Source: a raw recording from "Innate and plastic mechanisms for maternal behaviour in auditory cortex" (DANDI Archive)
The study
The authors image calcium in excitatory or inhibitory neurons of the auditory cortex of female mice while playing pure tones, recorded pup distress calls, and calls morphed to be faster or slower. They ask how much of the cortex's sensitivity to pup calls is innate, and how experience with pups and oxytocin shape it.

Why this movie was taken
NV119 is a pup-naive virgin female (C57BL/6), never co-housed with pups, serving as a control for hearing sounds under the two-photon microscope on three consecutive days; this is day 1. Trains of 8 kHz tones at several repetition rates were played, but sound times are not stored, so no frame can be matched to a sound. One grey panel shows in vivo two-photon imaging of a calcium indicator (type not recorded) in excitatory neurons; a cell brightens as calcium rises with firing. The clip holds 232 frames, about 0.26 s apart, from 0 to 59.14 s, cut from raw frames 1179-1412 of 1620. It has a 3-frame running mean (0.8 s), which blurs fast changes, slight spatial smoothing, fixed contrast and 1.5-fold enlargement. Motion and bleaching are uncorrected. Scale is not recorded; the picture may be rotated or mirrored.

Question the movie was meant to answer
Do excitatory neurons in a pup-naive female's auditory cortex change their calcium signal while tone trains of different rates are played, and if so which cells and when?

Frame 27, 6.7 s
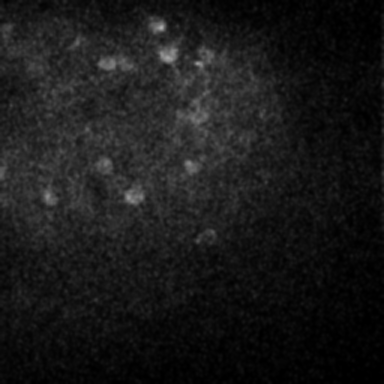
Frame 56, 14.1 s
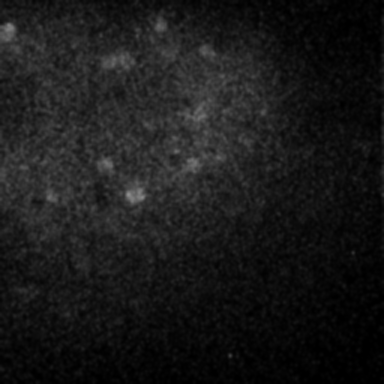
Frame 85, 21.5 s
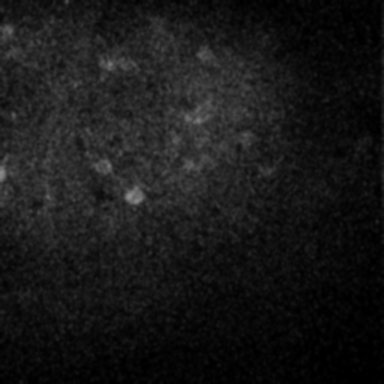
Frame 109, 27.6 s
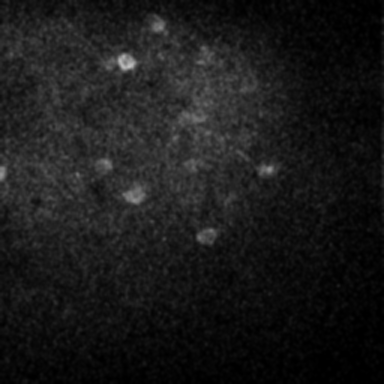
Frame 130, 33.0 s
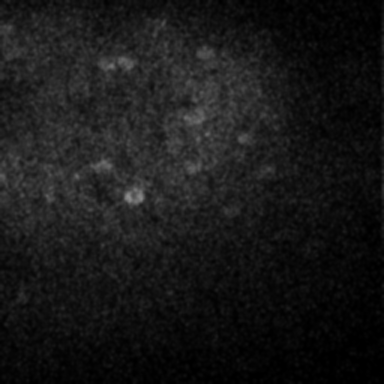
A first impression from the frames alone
One neuron keeps a near-10 s beat while different partners join each cycle. Seen: this soma brightens near 6, 16.6, 26.6, 37, 46.5 and 57 s, in about the same place each time. The other cells vary by cycle: the flank neuron near 16.6 and 26.6 s, one touching neuron near 27.6 s, the rounded neuron only from about 38 s. Inference: it may respond to every tone train whatever its rate, while the other cells join only for some rates or by chance. At about 0.26 s per frame the spacing is close to 40 raw frames, so 1620 raw frames would hold about 40 such periods, as a fixed trial interval could give. A slow internal rhythm remains possible. A weaker off-beat rise near 14.1 s, during a small slip, counts against perfect pacing.

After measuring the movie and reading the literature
One sound-cortex neuron repeats on a 10-second schedule
In one mouse hearing tone trains, 1 of 17 measured neurons lit up in 6 of 6 cycles about 10.2 seconds apart while the others joined only some cycles, most likely because a fixed sound schedule drove a reliable cell, although the sound times themselves were never stored.

First, what could not be tested. Sound times are not stored, behaviour is not recorded, and only six of perhaps forty cycles are in the clip. Cause, rate dependence and persistence are therefore untested.

What is seen is clear. The soma at the edge of the labelled tissue brightens in 6 of 6 cycles, with half-rises at 5.8, 16.2, 26.5, 36.8, 46.5 and 56.9 s, each 9.5-16.9 noise SD after correcting for the running mean. It is the only one of 17 measured regions to do so; the next passes 4 of 6, and at the opposite phase this soma scores 0 of 5. Local background is flat and registration does not remove the events. The running mean blurs onsets but cannot make such a recurrence in one soma. A smaller off-beat rise near 14 s is also real.

The spacing suggests the experiment's schedule. The fitted period is 39.81 +/- 0.22 frames and cycle similarity is highest at 40. The lengths 1620 and 1220 equal 40 or 30 blocks of 40 plus 20; reading those as trials is inference. In NV103, another naive mouse played tone trains, two cells rise at nearly the same raw frame numbers, and rises are commonest at the same phase. A private rhythm would not be expected to share absolute timing across mice.

Against this reading, NV103's fitted period is 41.2-41.4 frames, none of its 5 regions rises in every cycle, and its trace correlates with this soma's at only 0.36 at zero shift, unremarkable among shifts. Event locking is weak in both train movies (p = 0.029 and 0.038, uncorrected) and absent in four others, although NV77 shows a similar excess of rises at that phase. The jitter exceeds photon noise.

The other cells do vary by cycle, but do not form repeating groups: cycles 1 and 6, which should match if five rates rotate, give rho 0.11 for cells and 0.87 for neuropil. One pair cannot decide. The rounded cell was already decaying at clip start.

Movement or arousal on each trial remains possible, since image shifts accompany two cycles.

Changing ensembles across repeats of one sound are described in PMC12685297, and rate-indifferent cells driven by click trains in PMC3655960. What remains new is one example. The source paper could not be opened. Folding all 1620 raw frames against the stimulus log would settle it.

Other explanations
1. Slow internal rhythm (about 10%). FOR: jitter of 0.9 frame exceeds noise; off-beat rise. AGAINST: best at 40 frames; similar absolute phase in another mouse.
2. Chance regularity (about 5%). FOR: the cell was chosen because it looked regular; with free period and phase 'left' also scores 5 of 5 at 44 frames. AGAINST: 6 of 6 at the scheduled phase, 0 of 5 opposite; corrected p about 0.02.
3. Movement, startle or arousal each trial (about 15% as a contributor, overlapping with the schedule explanation). FOR: image shifts at 39 and 48 s; shift trace has a weak 40-frame peak, about 0.28 (read from plot). AGAINST: four other cycles have small shifts. Behaviour not recorded.
4. Drift, focus, bleed-through or processing (<3%). The 3-frame mean and fixed contrast blur onsets by about a frame but cannot create a 40-frame recurrence in one soma; registration and ring subtraction keep it. The excerpt limits the view to six of perhaps forty cycles, so persistence is unknown.
5. Partners form repeating rate-specific groups: not shown. Cycles 1 and 6 should match if five rates rotate; cell patterns do not (rho 0.11; highest of any pair 0.49 for 2 and 4), neuropil does (0.87, but 2 and 6 also 0.80). One testable pair.

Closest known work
Nearest: PMC12685297 (passages opened): repeated presentation of one sound in auditory cortex activates differing ensembles. Same: partners change by cycle. Differs: tones with holographic stimulation and known sound times.
PMC3655960 (passages opened): awake rat units driven by click trains whose timing and firing rate do not depend on repetition rate. Same as the proposed rate-indifferent cell. Differs: electrophysiology, rat, known stimuli.
PMC7459331 (passages opened): sparse L2/3 cells answering a sound reliably trial by trial, mostly after training. Differs: trained sounds.
PMC6901683 (passages opened): A1 signal and noise correlations; background.
PMC5298853, PMC11968106 (search openings only): 0.02 and 0.01-0.03 Hz rhythms, slower than 0.1 Hz here.
Left as new: only this one example in a naive female, with no new principle.

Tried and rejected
Latency coding of tone interval: phases rank with file-name order (rho 0.9) in one of five rotations, but NV103 cells fit best in another (1.0, 0.7). Post hoc, inconsistent.
Whole-field beat: field mean peaks near 43-44 frames (from plot), not 40.
Automatic ROI search near 40 frames: one weak hit (NV77, 0.36) in 159 call and pure-tone ROIs; finds the soma (0.75); in NV103 gives 42 (0.73), outside its 39-41 window.
Event locking at 40 frames in the four other movies: p = 0.50, 0.50, 0.84, 0.24.
Uncorrected SD units replaced by corrected ones; counts changed only for two ROIs, from 0 to 1 of 6.

